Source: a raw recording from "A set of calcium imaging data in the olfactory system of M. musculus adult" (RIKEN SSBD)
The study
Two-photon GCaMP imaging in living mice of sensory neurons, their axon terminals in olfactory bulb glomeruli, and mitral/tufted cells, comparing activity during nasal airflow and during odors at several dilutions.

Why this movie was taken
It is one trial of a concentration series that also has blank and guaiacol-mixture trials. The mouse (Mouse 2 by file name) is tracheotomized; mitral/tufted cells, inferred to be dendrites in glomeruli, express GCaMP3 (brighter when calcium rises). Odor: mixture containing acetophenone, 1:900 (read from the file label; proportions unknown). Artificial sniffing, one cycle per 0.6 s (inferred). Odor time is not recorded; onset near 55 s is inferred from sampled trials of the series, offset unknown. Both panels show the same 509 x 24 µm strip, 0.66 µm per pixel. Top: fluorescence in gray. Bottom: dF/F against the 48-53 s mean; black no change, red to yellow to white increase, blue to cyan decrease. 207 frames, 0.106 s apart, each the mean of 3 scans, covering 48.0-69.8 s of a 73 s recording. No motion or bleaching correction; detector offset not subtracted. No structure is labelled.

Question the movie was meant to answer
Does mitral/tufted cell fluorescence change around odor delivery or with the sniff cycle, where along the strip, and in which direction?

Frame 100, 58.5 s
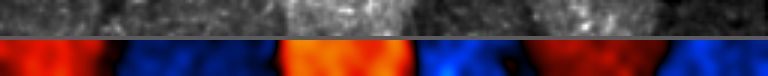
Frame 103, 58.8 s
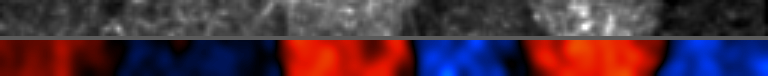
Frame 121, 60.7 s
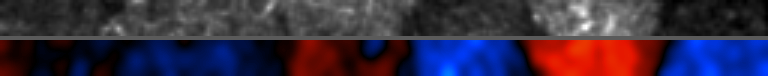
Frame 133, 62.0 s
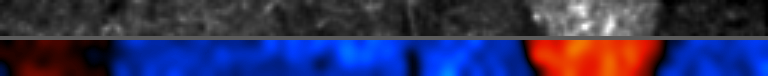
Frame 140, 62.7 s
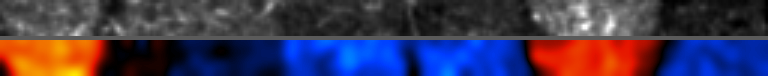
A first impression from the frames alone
Near 61 s one rhythmic unit goes silent and the other moves to a higher calcium level with its sniff swing unchanged. Seen in frames: middle-left tufts are about 37% above their mean at the 60.4 s peak, nearly at baseline by 61.0 s and clearly depressed by 61.7-62.0 s with no ripple. The patch climbs from a moderate rise to its strongest level by 61.7 s. From the notes, its per-sniff swing stays near 20-25%, and the other three odor trials also change near 61 s but with the patch falling. Inference: odor offset removes drive from the middle-left unit and lifts a tonic inhibition from the patch. A steady offset added to an unchanged rhythm suggests a tonic conductance and not stronger phasic sensory input. Valve timing is unrecorded.

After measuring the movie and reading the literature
One glomerulus brightens as another quiets at offset
In one of four odor trials in one mouse, at about the time the odor seems to end, one cluster of smell-relay dendrites fell silent while a nearby cluster that was already active grew brighter for about two seconds; why it did so was not tested.

The claim kept is small: in 1 of 4 odor trials, in one mouse, and in 0 of 1 blank, one glomerulus rose while another fell silent at about 61 s. The tests needed for a cause (valve record, varied odor duration, sensory terminals, GABA block, a repeat at 1:900) cannot be run here. Those that could be run did not support the reader's mechanism.

Seen. Mitral/tufted dendrites in each glomerulus move together. C falls from a cycle mean of +53% to -47% and its sniff swing shrinks from 48% to 1%. E, flat at about 50%, climbs to 84% in roughly two sniffs and is back near 54% by 63.7 s. The step of +26 to +31 compares with at most +1.2 elsewhere in that odor period, and +16 anywhere away from the switch in the four odor trials. All pixels of E rise and the strip barely shifts. Averaging, smoothing or excerpting could blur the timing but not make neighbours move in opposite directions.

Onset time differs between trials by 0.56 s, and C or B falls 5.94-6.09 s after it in 4 of 4 odor trials. That the odor lasts 6 s is an inference. The blank also changes slightly, with C and D down 14, so airflow probably changes as well; blank E steps by -4.

Against the reading. In the other three odor trials E falls at the switch, by 101, 47 and 27. In acetophenone 1:100 C was already silent by 60 s with no rise in E. In the main movie A, D and F were no longer excited by 61 s. And the reader's key argument, an unchanged swing, is not robust: the ratio after to before is 1.00, 1.08 or 1.31 depending on the window, while proportional scaling predicts about 1.2.

Untested. Release from inhibition within the bulb is still the best single account, helped by the dip of E at odor onset, but its source and form are unknown. Release from receptor antagonism, which is widespread in mouse sensory neurons, is a serious rival, because input to E was not imaged.

Offset reorganisation of mitral/tufted glomeruli, with release of inhibition suggested, is published in PMC13066794. What is left is a clear single example, with a mixture and artificial sniffing (inferred), of an already excited, sniff-locked glomerulus rising further. The source paper was not found and may plot this trial.

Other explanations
1. Sensory input to E rises or persists at offset (release from receptor antagonism in a mixture, or lingering odor). About 0.28. For: E keeps its sniff phase and stays elevated for about 7 s, so some drive persists; antagonism is widespread in mouse sensory neurons (PMC7335155). Against: E is larger at Acp 1:100 than at 1:900 (138% vs 51%), so a falling dose alone should lower it, if dilution scales all components (unknown). Needs terminal imaging; not possible here.
2. Falling concentration takes a non-monotonic E out of an inhibited regime. About 0.1. Acp dose order is against; Gua (136% at 1:8100, 128% at 1:300) does not exclude it.
3. Cortical feedback or intrinsic rebound. About 0.08. E was excited, not below baseline, just before 61 s, which disfavours pure rebound; feedback is untestable here.
4. Valve or airflow step. About 0.05. Blank E steps by -4 and C and D by -14, so the air stream probably does change; E goes the other way and far less, but an airflow change acting on an odor-driven E was not tested.
5. Spontaneous fluctuation coinciding with offset. About 0.04. Largest rise away from offset is +1.2 in this trial's odor period and +16 anywhere in the four odor trials, against +26 to +31 here; still one event.

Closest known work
Nearest: PMC13066794 (opened). Thy1-GCaMP6f mitral/tufted dendrites in mouse glomeruli; ON and OFF patterns are anticorrelated after 5 s odors, with release of local inhibition suggested. Same: cell class, glomerular readout, reorganisation at offset, proposed mechanism. Different: awake mice, passive single odors; mixtures and concentration series are named there as still to be tested. Left as new: one single-trial example, in a tracheotomized mouse with a mixture, where an already excited glomerulus rises further and stays sniff-locked.
PMC3578271 (opened): juxtaglomerular OFF responses tracking odor duration; 2% of responding glomerular regions are OFF. Different: mostly interneurons, pure OFF.
PMC6397952 (opened): M/T cells selective for concentration decrements within a sniff. Different: spikes, awake.
PMC11908152 (opened): non-monotonic M/T glomeruli explained by inhibition. Different: offset not found in passages read.
PMC8127944 (opened): cites excitatory rebound in tufted cells after inhibition; no matched case.
PMC7335155 (opened): receptor antagonism, basis of rival 1.
PMC5719977 and PMC4219419 (opened): no matching offset result in passages searched.

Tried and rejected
Rejected as causes of the E rise: bleaching, focus, motion, saturation, repeated frames; bleed-through from C (opposite sign, all E pixels rise).
Unlikely: valve or airflow alone (blank).
Not supported: C or B as sole inhibitor of E.
Not supported: unchanged swing as evidence for a tonic conductance. My first draft leaned on one window; other windows gave 1.08 and 1.31.
Not supported: a brief offset bump in E in all odor trials; first-cycle deviation is +13.8 in Gua300, +0.2 in Gua8100, -58 in Acp100.
Processing: each frame averages 3 scans (0.106 s, about 5.7 frames per sniff), E is a spatial mean, and brightness was recovered from an 8-bit, gamma-adjusted, smoothed movie. These limit timing to about 0.1 s and blur single-sniff peaks, but cannot make C and E move oppositely. The uncorrected detector offset and inexact swing sampling can bias the additive test. The excerpt starts at 48 s and omits the last 3 s; neither affects the step.
Two scripts failed on coding errors, rerun as checks.

